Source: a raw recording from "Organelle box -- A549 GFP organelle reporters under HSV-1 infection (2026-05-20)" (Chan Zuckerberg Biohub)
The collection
Live A549 human lung adenocarcinoma cells, each well carrying one of eight GFP-tagged organelle markers, are filmed uninfected or with mCherry-tagged herpes simplex virus 1 (HSV-1) at MOI 3. For this marker there are 16 fields from one infected well (C5) and 9 from one uninfected well (D5). Fields of a well may overlap and are not independent replicates.

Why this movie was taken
It is one field of infected well C5, not chosen for what it shows, so it may be uneventful. Top left: GFP-RAB11A, a marker for recycling endosomes (the archive's maximum projection, which may not span the full cell depth). Top right: label-free phase, one plane, reconstructed from brightfield. Bottom left: the virus's mCherry, which fills infected cells, one plane. Bottom right: Hoechst (DNA), one plane. Spinning-disk confocal, 0.349 µm per pixel. Only 8 frames, at 0, 3, 6, 9, 12, 15, 18 and 21 h after virus was added; cells can move, divide or detach unseen between frames. Fluorescence has fixed contrast and gamma 0.7; the brightest parts can saturate. Bleaching, drift and focus are uncorrected.

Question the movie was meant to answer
Over 21 h after virus addition, do the RAB11A signal, cell shape, nuclei and viral mCherry change, and if so when and in which cells?

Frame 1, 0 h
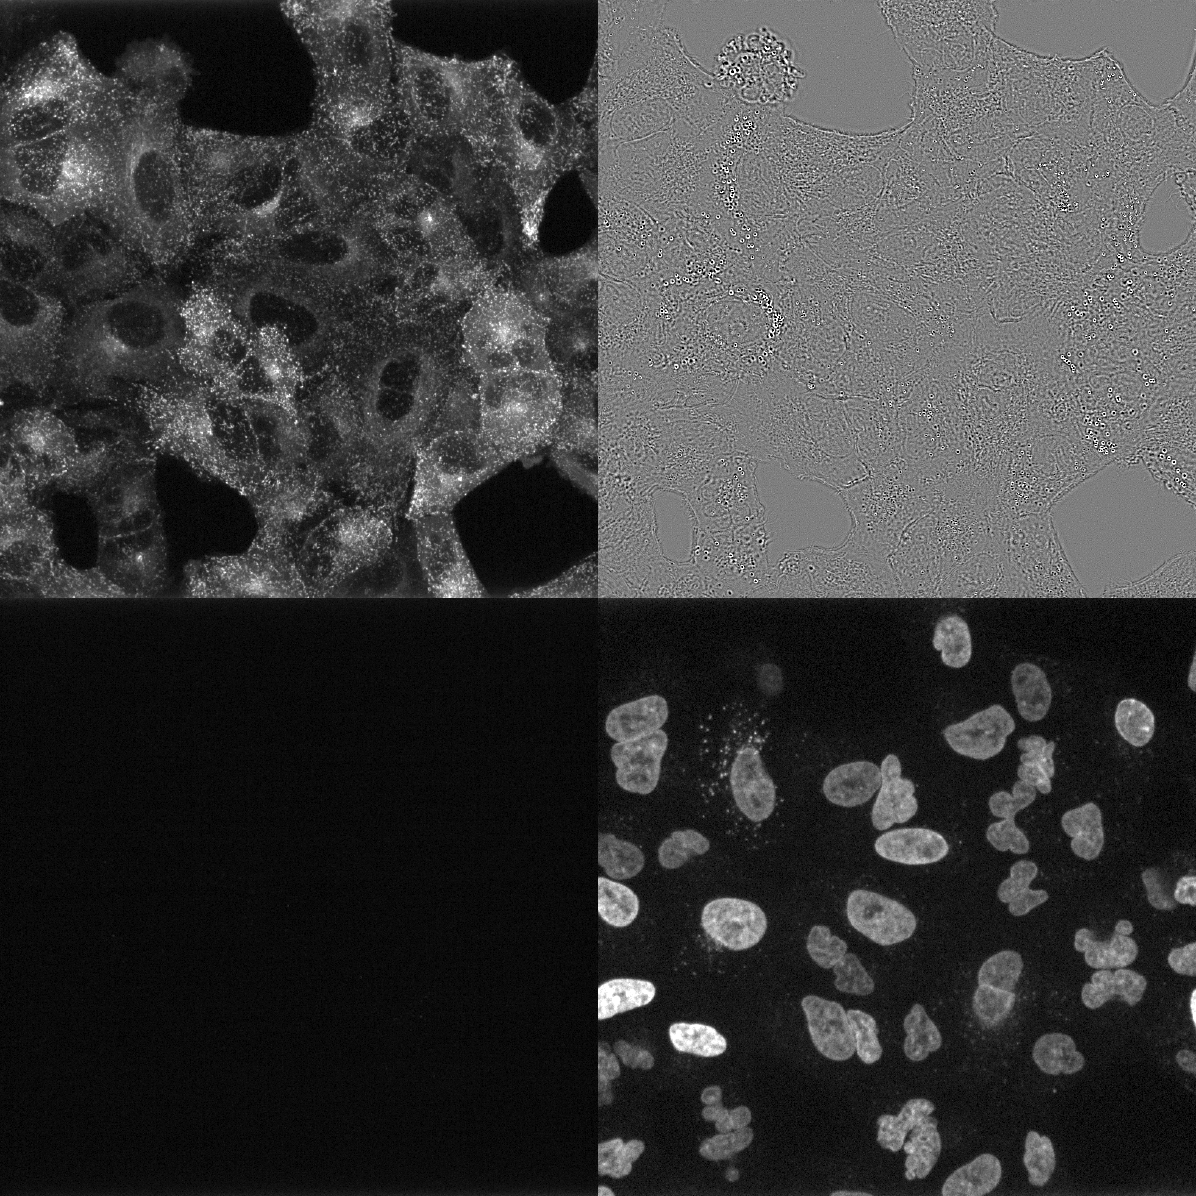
The A549 cells are still in their pre-expression state: a spread epithelial sheet with a few gaps, in which no cell makes detectable viral mCherry. That is expected, since incoming HSV-1 must fuse, travel along microtubules to the nucleus and begin transcription before the reporter can fill a cell.

RAB11A is a small GTPase that, when GTP-bound, recruits motors and tethers to carry internalised receptors and membrane from recycling endosomes back to the surface. Here GFP-RAB11A marks scattered cytoplasmic puncta and, in many cells, a dense cluster beside the nucleus, probably the pericentrosomal recycling compartment. The nuclei exclude it, while a diffuse haze probably includes cytosolic RAB11A. Expression differs greatly between neighbours, so each cell is best compared with itself.

Many nuclei are lobed or closely paired, while others are smooth ovals; this irregularity precedes any viral expression and cannot later be credited to infection by itself. One cell at a gap's edge is already rounded and granular, and refractile droplets or vesicles crowd several others. Hoechst-positive specks around one nucleus could be dye in lysosomes or extranuclear DNA.

The experiment asks whether infection reorganises this compartment. HSV-1 redirects host membranes for envelopment and egress, and RAB11's role there remains debated.

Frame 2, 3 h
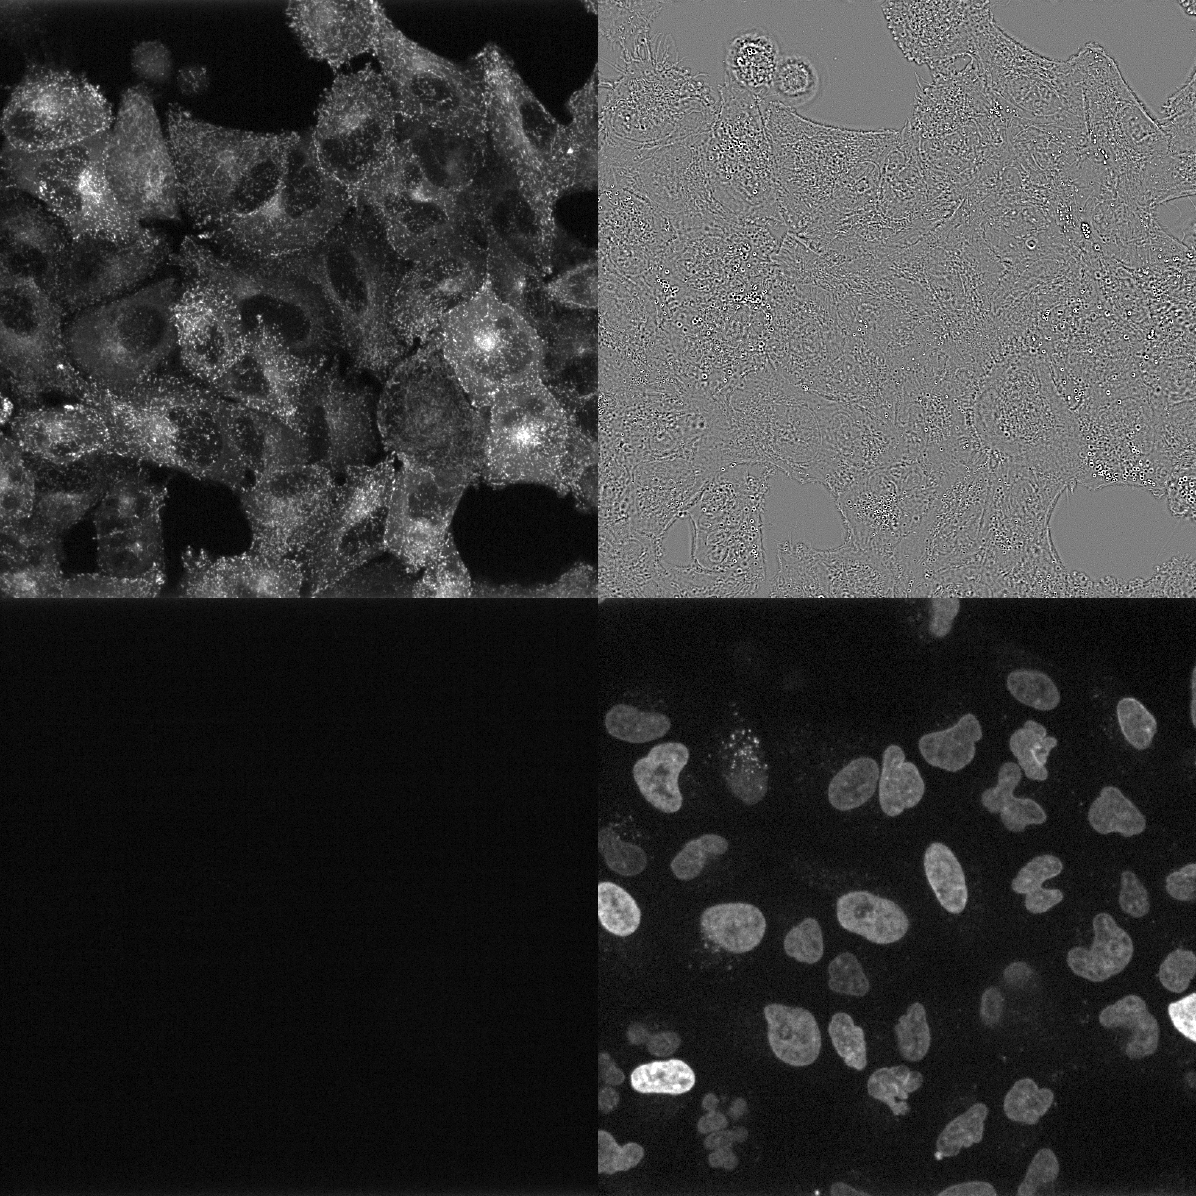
One cell has probably already begun viral expression at 3 h: the cell with paired nuclei carries a very faint mCherry haze that matches its own outline, while every other cell stays at background. Elsewhere viral entry and the first transcription may be under way, but this reporter cannot show them.

The sheet is remodelling without yet losing ground: neighbours shift and some margins pull in or round up, but cells still cover about the same area. The faintly expressing cell has drawn into a clear, rounded outline, while its nuclei have separated and dimmed, probably because it thickened and lifted them from the single Hoechst plane rather than lost DNA. Two adjacent RAB11A-rich cells now have tighter, brighter juxtanuclear clusters, consistent with recycling membrane gathering around the centrosome by dynein transport. Other cells keep dispersed puncta, so this is not a field-wide response.

Some deeply lobed nuclei have become smoother and crescent-shaped, suggesting that their folds are partly reversible. The Hoechst specks gathered as their host cell narrowed, favouring dye in cytoplasmic vesicles. A second rounded body now lies beside the granular one at the gap. Migration, handling stress or early infection could explain these changes.

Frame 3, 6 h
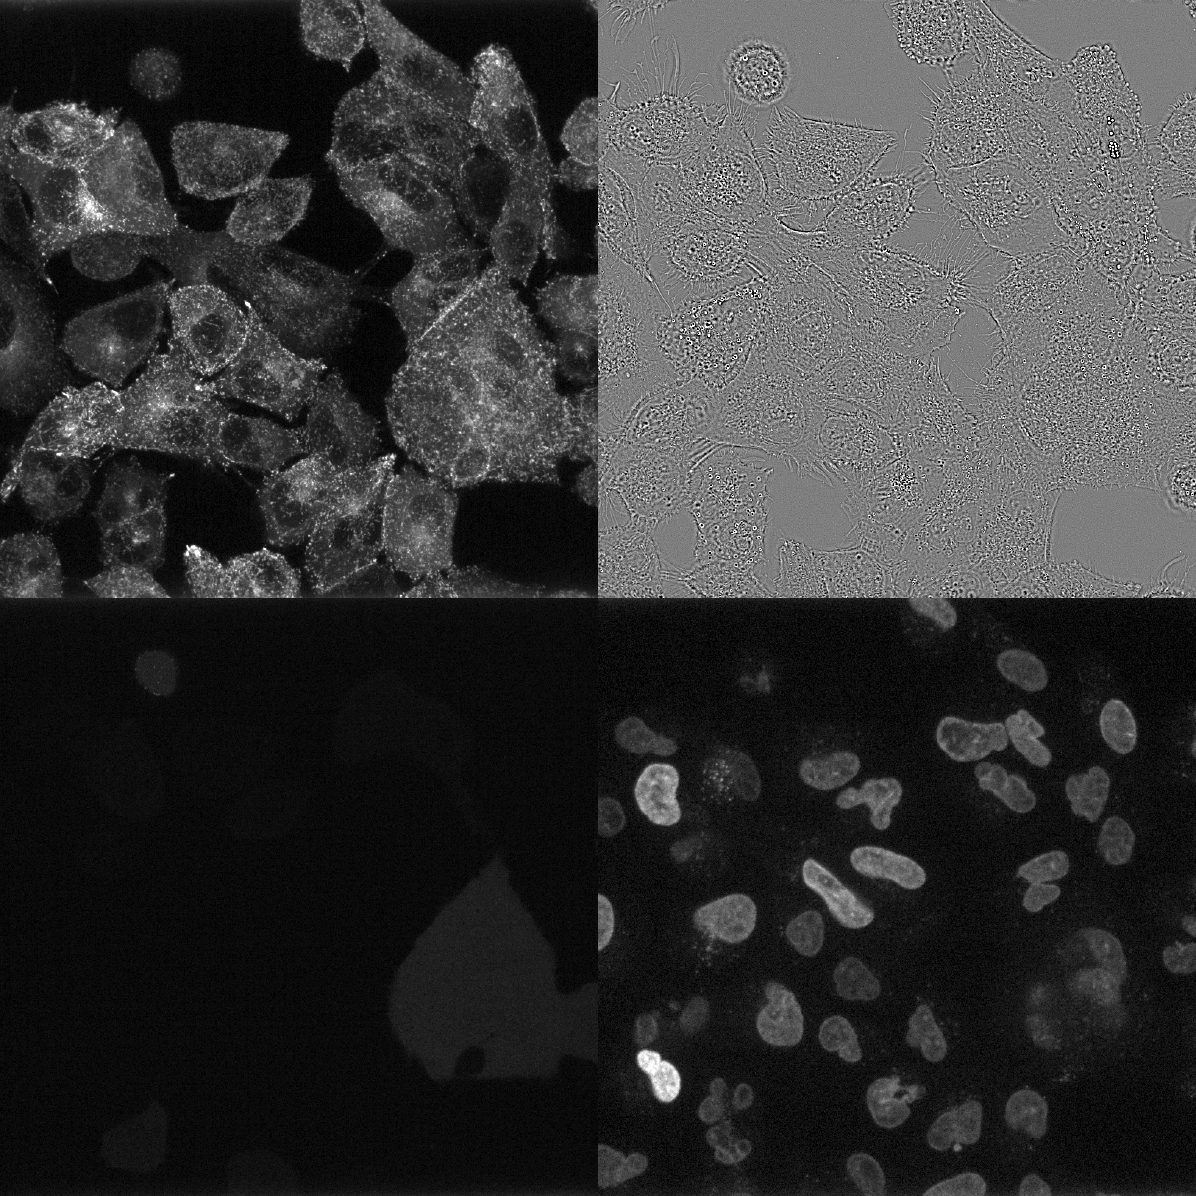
HSV-1 expression is now plain in several cells. mCherry fills a very large cell, the rounded cell at the gap and a cell near the lower edge, with fainter signal in several others. Neighbours differ probably because genome dose and timing of entry differ.

The large cell is probably a syncytium. The paired-nuclei cell, the one already faintly mCherry-positive at 3 h, and its two RAB11A-rich neighbours have been replaced by one continuous body, its mCherry nearly even across their former borders and about four blurred nuclei lying inside. HSV-1 glycoproteins gB, gD and gH/gL can drive such fusion, and an early expresser would be the first cell to display them, though the merger itself fell between frames. The two bright juxtanuclear RAB11A clusters have dispersed into puncta across the shared cytoplasm, so their tightening at 3 h did not last.

Elsewhere, cells have contracted and gaps have opened: cells cover about 71% of the field, down from 83%, leaving retraction fibres that show adhesion sites persisting as cell bodies withdrew. Cells with little or no mCherry also retract, so this could be infection below detection or paracrine signalling. Handling stress alone is less likely, because sheets in the uninfected well spread over the same hours.

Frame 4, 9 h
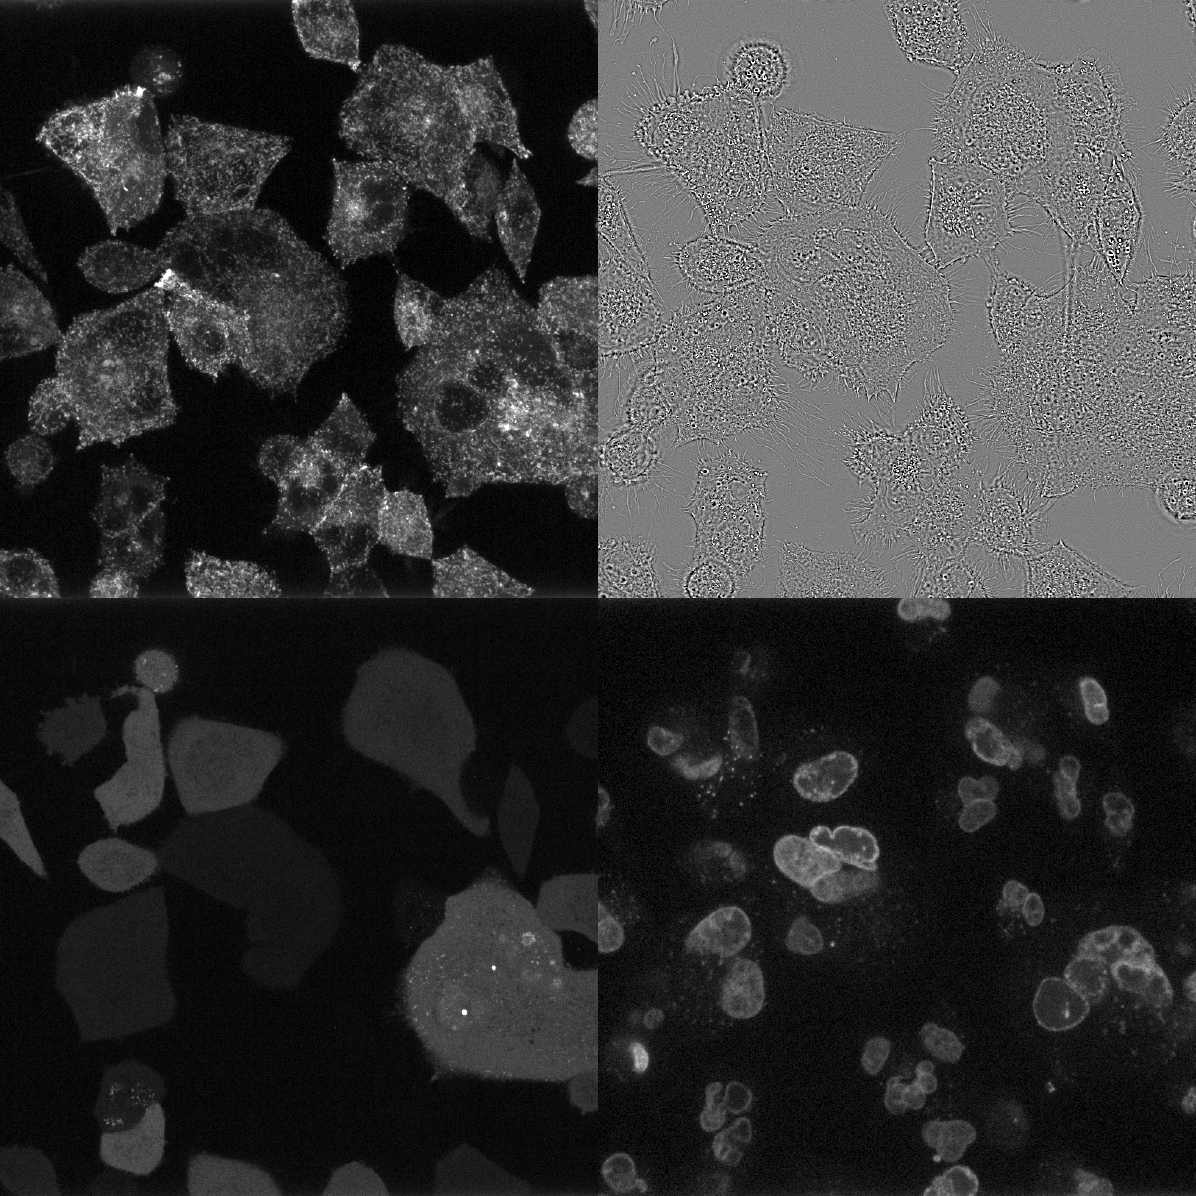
HSV-1 gene expression has spread from a few cells to much of the field. mCherry has risen sharply in the large syncytium and now fills many separate cells, though a compact lower cluster remains dark. Later onset could reflect slower entry, lower genome dose or infection by neighbours.

Fusion has probably spread too. A central body carries dim, continuous mCherry around three crowded nuclei, while an mCherry-dark cell beside it stays distinct. The broad left cell now holds two large nuclei under one even mCherry signal where separate cells lay at 6 h, and the broad upper-right cell encloses several nuclei. The mergers themselves fell between frames, and some cells could have been multinucleate before.

Chromatin has begun to move. In the first syncytium several nuclei have swollen and their Hoechst forms rims, and one nucleus of the central syncytium and that of the triangular upper-central cell are rimmed as well. Expanding viral replication compartments are known to push host chromatin outward (PMC6832731), which probably explains this.

The first syncytium's RAB11A has regathered beside these nuclei, about twice as bright there as in its periphery, perhaps around pooled centrosomes, whereas the central one keeps fine, scattered puncta. Infection thus produces no single RAB11A pattern yet.

Gaps have widened, with cells covering about 57% of the field, and retraction fibres fringe many cells. The dark lower cluster has contracted too, so retraction does not require detectable mCherry.

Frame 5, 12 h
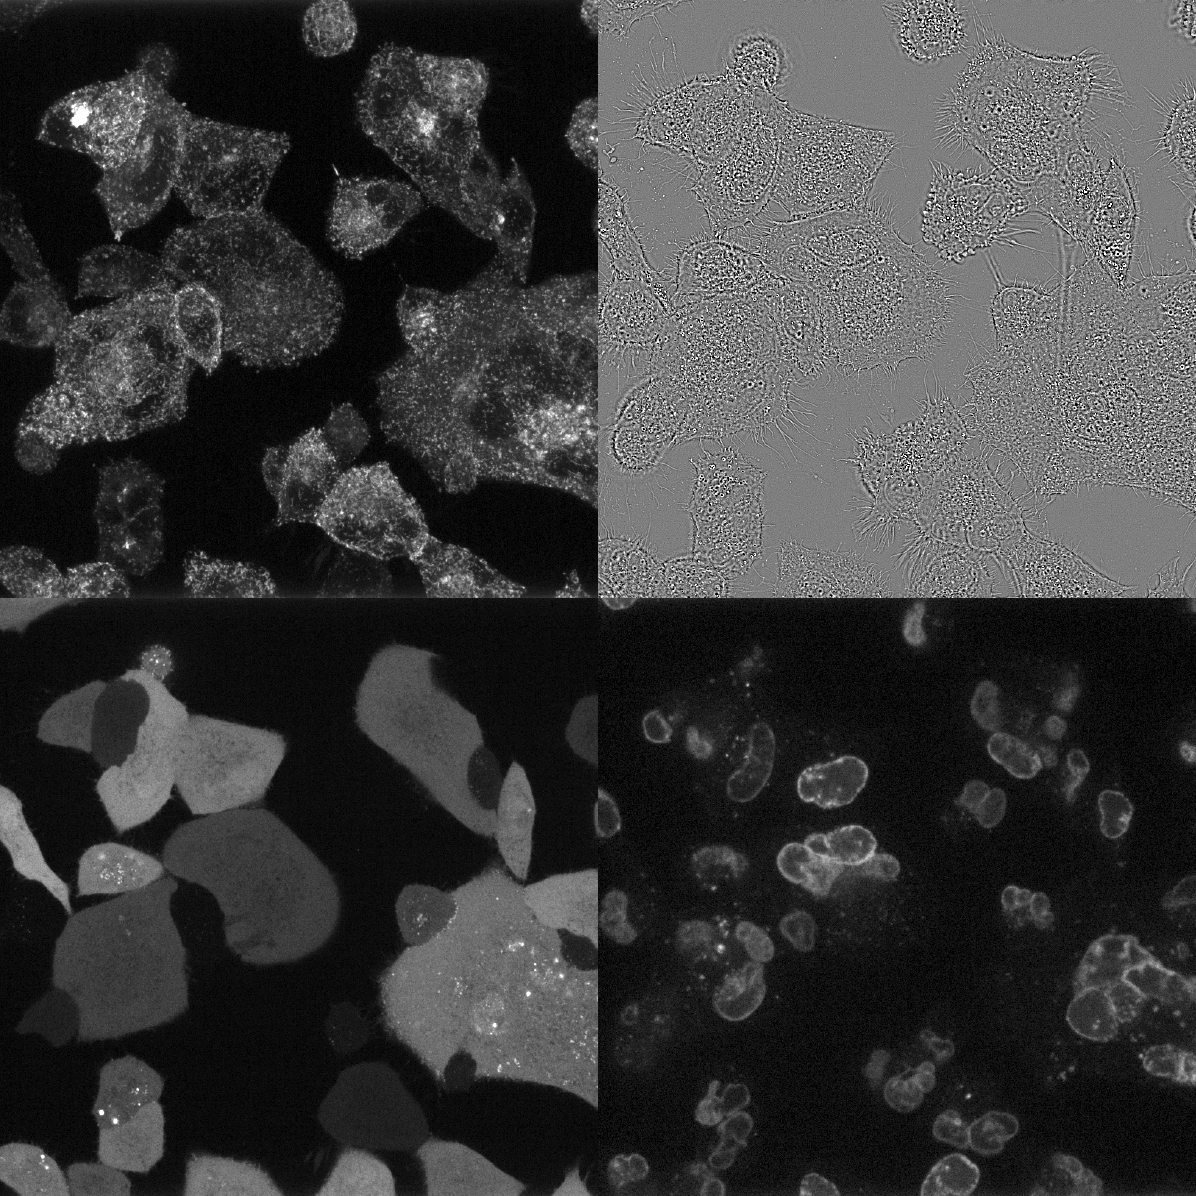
Infection is now in a productive-looking phase: mCherry has risen in nearly every expressing cell and has switched on in late starters, including part of the formerly dark lower cluster. Chromatin follows. The nucleus of the triangular upper-central cell, already rimmed at 9 h, and now a second nucleus of the central syncytium concentrate Hoechst at their edges, as viral replication compartments probably displace host DNA. The square cell near the upper right remains mCherry-dark, contracts, and keeps paired nuclei without such rims, so contraction and nuclear remodelling are separable.

A further fusion is possible in the lower cluster, where one broad body with even, faint mCherry now encloses two nuclei, and a third nucleus has come into view in the left syncytium. Elsewhere sharp mCherry steps persist between touching cells, so contact alone does not merge cytoplasm.

RAB11A has condensed into an intense mass in the upper-left cell and a smaller one in the upper-right cell, perhaps through dynein-driven gathering or blocked recycling. The upper-right cell holds several nuclei and is probably itself fused, so fusion does not prevent this collapse. The central syncytium stays dispersed, and the first keeps its loose perinuclear gathering. mCherry puncta multiply in the first syncytium and a small left-hand cell, perhaps reporter in lysosomes or aggregates.

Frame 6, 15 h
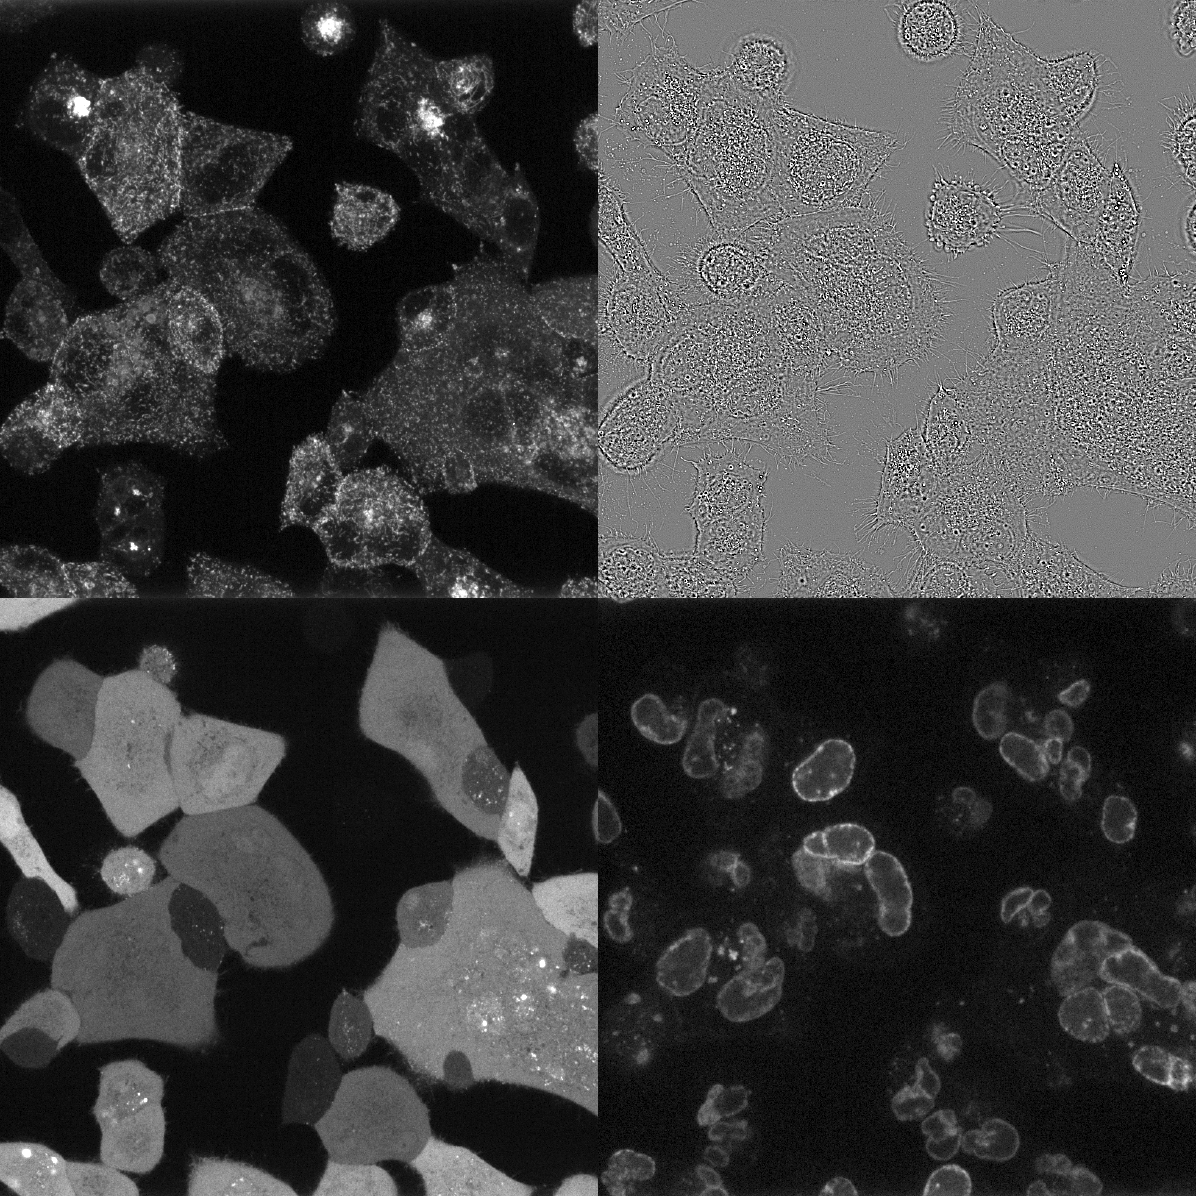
HSV-1 expression is now reaching most of the late starters, while cell fusion continues. The weakly expressing cell within the upper-left group has vanished as a separate territory: its brighter neighbour now carries even mCherry across that site and holds two nuclei, so the two probably fused, although displacement between frames is possible. Several formerly dark cells beside the syncytia now glow faintly yet keep sharp borders, which argues for their own infection rather than shared cytoplasm.

RAB11A increasingly gathers into compact masses: newly in the round cell at the top, and more intensely in the upper-right cell. The round cell's mass appears together with its first, barely detectable mCherry, so a high reporter level is not needed for this collapse. Rounding might contribute, but the upper-right cell remains spread. In the left syncytium RAB11A takes another form, collecting on large rounded bodies near the nuclei, perhaps swollen endosomes.

In the central syncytium a further nucleus, hazy at 12 h, is now large and Hoechst-rimmed, extending the chromatin displacement. The small left-hand cell has rounded into a sphere, losing adhesion. The square cell and the small cell beside the upper-right cell show their first faint mCherry, while their RAB11A is still a mesh of puncta and filaments. The square cell is also rounding, so its rounding may belong to early infection.

